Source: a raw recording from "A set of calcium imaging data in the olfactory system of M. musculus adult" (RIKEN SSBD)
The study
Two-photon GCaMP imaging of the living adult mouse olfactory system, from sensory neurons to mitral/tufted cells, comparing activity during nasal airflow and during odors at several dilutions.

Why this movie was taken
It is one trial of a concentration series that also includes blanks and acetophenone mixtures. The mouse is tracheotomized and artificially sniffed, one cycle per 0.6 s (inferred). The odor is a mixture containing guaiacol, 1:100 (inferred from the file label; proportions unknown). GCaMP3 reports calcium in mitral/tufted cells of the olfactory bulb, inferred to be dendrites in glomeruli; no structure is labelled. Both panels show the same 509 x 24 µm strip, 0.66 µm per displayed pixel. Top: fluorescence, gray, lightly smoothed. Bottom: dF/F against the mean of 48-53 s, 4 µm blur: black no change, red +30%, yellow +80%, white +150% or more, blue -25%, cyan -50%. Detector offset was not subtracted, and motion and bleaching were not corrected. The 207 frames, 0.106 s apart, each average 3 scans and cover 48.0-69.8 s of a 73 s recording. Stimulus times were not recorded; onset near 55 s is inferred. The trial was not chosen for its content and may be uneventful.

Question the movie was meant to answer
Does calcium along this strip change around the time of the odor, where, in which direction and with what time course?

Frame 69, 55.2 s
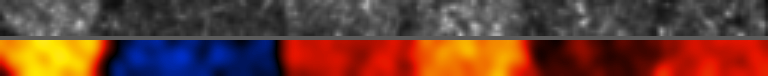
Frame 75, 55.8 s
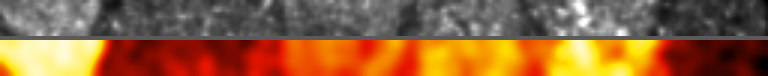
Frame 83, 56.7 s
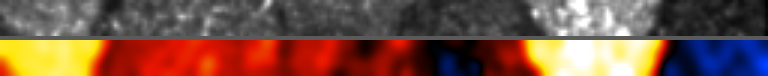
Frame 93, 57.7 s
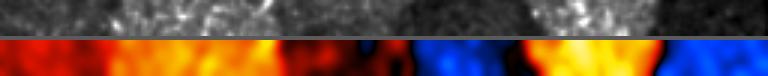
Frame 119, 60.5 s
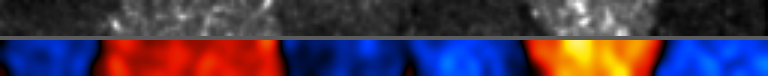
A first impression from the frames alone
First-sniff response predicts the later state in reverse: the four glomeruli that rose at once end silent, and the two that did not rise end rhythmic. At 55.2 s, G1 (about +75%), G4 (+55%), G3 and G6 (about +25% each) rise, while G2 falls and G5 stays near baseline. By 62.5-69.8 s, G1, G3, G4 and G6 are 18-30% below baseline with almost no airflow rhythm, while G5 pulses on every sniff and G2 regains its pulses. The split is 4 of 4 against 0 of 2. One shared rule could explain the map without dedicated lateral inhibition. Sensory neurons most sensitive to the odor may be driven into adaptation or depolarization block and held there by lingering odor, also losing their airflow response, while less sensitive ones respond later and keep working. Receptor sensitivity is not measured here. The +25% rises barely exceed the blank's jump of about 20%, so G3 and G6 are weak members of the early group.

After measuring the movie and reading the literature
Early-firing glomeruli go silent mainly at strong doses
In one mouse, the four smell-processing units that fired first to a strong odor mixture later went dark and stopped following the airflow, but in weaker trials of another mixture some of the same units fired just as strongly at first and then recovered, so the size of the first response does not by itself predict the later state.

The proposed rule, that a glomerulus's first response predicts its later state in reverse, failed when tested beyond this trial. The pattern in the trial itself is real.

Before the odor, each of six glomeruli brightens a little with every artificial sniff. When the guaiacol mixture arrives, at about 55.1 s, G1, G4, G3 and G6 rise, G5 barely moves and G2 dims. Late in the movie 4 of 4 early risers sit 53-65% below their starting brightness with 2-4% of their rhythm, while 0 of 2 others do. Clipping, drift, frame averaging or bleaching cannot explain this; the blank keeps its rhythm in 6 of 6. But G6's early rise is barely above the blank's own jump, and G2 is also silent for about 3 s.

In the acetophenone mixture the same four glomeruli rise first at all three dilutions, with nearly unchanged first responses in G1 (dF/F 3.85, 3.95, 3.69) and G6. Yet the number that end silent is 3, 2 and 1 of 4 as the odor weakens. Over four trials it is 10 of 16 early cases against 0 of 8 others. Rank correlation with the late level runs from -0.54 here to +0.14 at 1:900; pooled p = 0.39. Being excited first looks necessary for lasting silence in this small set, resting on only two counterexample glomeruli, and it is not sufficient.

Dose does better. Rhythm returns sooner at weaker doses in 3 of 6 glomeruli (G1, G2, G6); G3 breaks the order, G4 stays silent at all doses, and G5 never loses rhythm. G2's place in the list shows that the effect is not limited to early responders, and G1 scarcely drops below baseline at the two weaker doses. These weaken a simple story.

PMC11633753 reports the nearest known case: at strong doses the most sensitive glomerulus collapses below baseline and rebounds after a dose-dependent delay, in sensory axons too, explained by depolarization block. PMC8059884 finds that suppressed output mostly follows reduced glutamate input. The reader's mechanism is therefore plausible, about 60% for G1, G4 and G6, but untested: no sensory input, odor concentration or receptor sensitivity was measured. Inhibition within the bulb is not excluded.

Limits: one mouse, one trial per dose, dose confounded with file order, odor times inferred, a recording cut at 69.8 s, and a likely source paper that could not be read. What may be left as new is narrow: the airflow rhythm vanishes with the odor response and returns in dose order in three glomeruli.

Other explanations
(a) Inhibition within the bulb: about 20% as main cause. For: G2 falls as others rise, and G2 and G3 do not fit simple block; PMC12236928 and PMC11908152 support interglomerular inhibition. Against: G6 recovers at 1:300 and 1:900 while G1 and G5 are strongly active. Not excluded.
(b) After-hyperpolarization or synaptic depression in mitral/tufted cells: about 10%. Against: equal first responses at 1:900 are followed by recovery in G1 and G6.
(c) GCaMP3 nonlinearity hiding rhythm at low calcium: about 5% alone, likely contributing; not tested.
(d) Trial order or run-down instead of dose: about 5%. If file numbers give time order, silence goes 3, 2, 1 in files 12-14, 0 in blank 17 and 4 in guaiacol 18, which is not a steady trend; but the odor changes too, and order is not recorded.
(e) Bleaching, drift, clipping, failed sniffing: rejected.
(f) Chance: a perfect 4-versus-2 split has a prior of 1 in 15 and did not repeat intact in 3 further trials.

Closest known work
NEAREST: PMC11633753 (opened in parts). Same: two-photon mitral/tufted glomeruli; the most sensitive, first-activated glomerulus goes from sustained response to rapid collapse below baseline at strong doses; rebound whose delay grows with dose; same collapse in sensory axons, surviving block of presynaptic feedback; explained by depolarization block. Different: ethyl tiglate, GCaMP6f; the passages read do not measure the airflow rhythm. Left as possibly new: the airflow-locked rhythm is lost with the odor response and returns in dose order in 3 of 6 glomeruli of one mouse.

PMC8059884 (opened in passages): glutamate input turns from inhalation-locked to highly adapting at higher dose, and suppression in output cells mostly follows reduced glutamate. Different: no post-odor silence map.

PMC11908152 (opened in passages): more sensitive glomeruli are more non-monotonic, explained by inhibition. Different: amplitudes during odor.

PMC12236928 (opened in passages): early channels suppress later ones, within a sniff; opposite emphasis.

PMC4585128 (abstract only): habituation after 30 s of odor reflects reduced peripheral input.

Lecoq et al. 2009: cited in checks, not opened.

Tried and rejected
First-sniff size as a predictor of late mean and rhythm, raw, blank-subtracted and with added offset: rho with late mean is negative at 1:100 (-0.26 to -0.54), about zero at 1:300 (-0.09 to 0.03) and slightly positive at 1:900 (0.03 to 0.2). Silent counts over three windows and three thresholds: falling trend with dilution kept, individual counts move by one. Clipping, saturation, drift, run-down: rejected as causes of lost rhythm. Blank registration is poor (shift about 6-10 displayed pixels, correlation 0.34), so blank subtraction is approximate. Corrected from my first draft: G1 at 1:300 does lose most of its rhythm briefly (28% at 60.6 s) before recovering at 62.2 s.

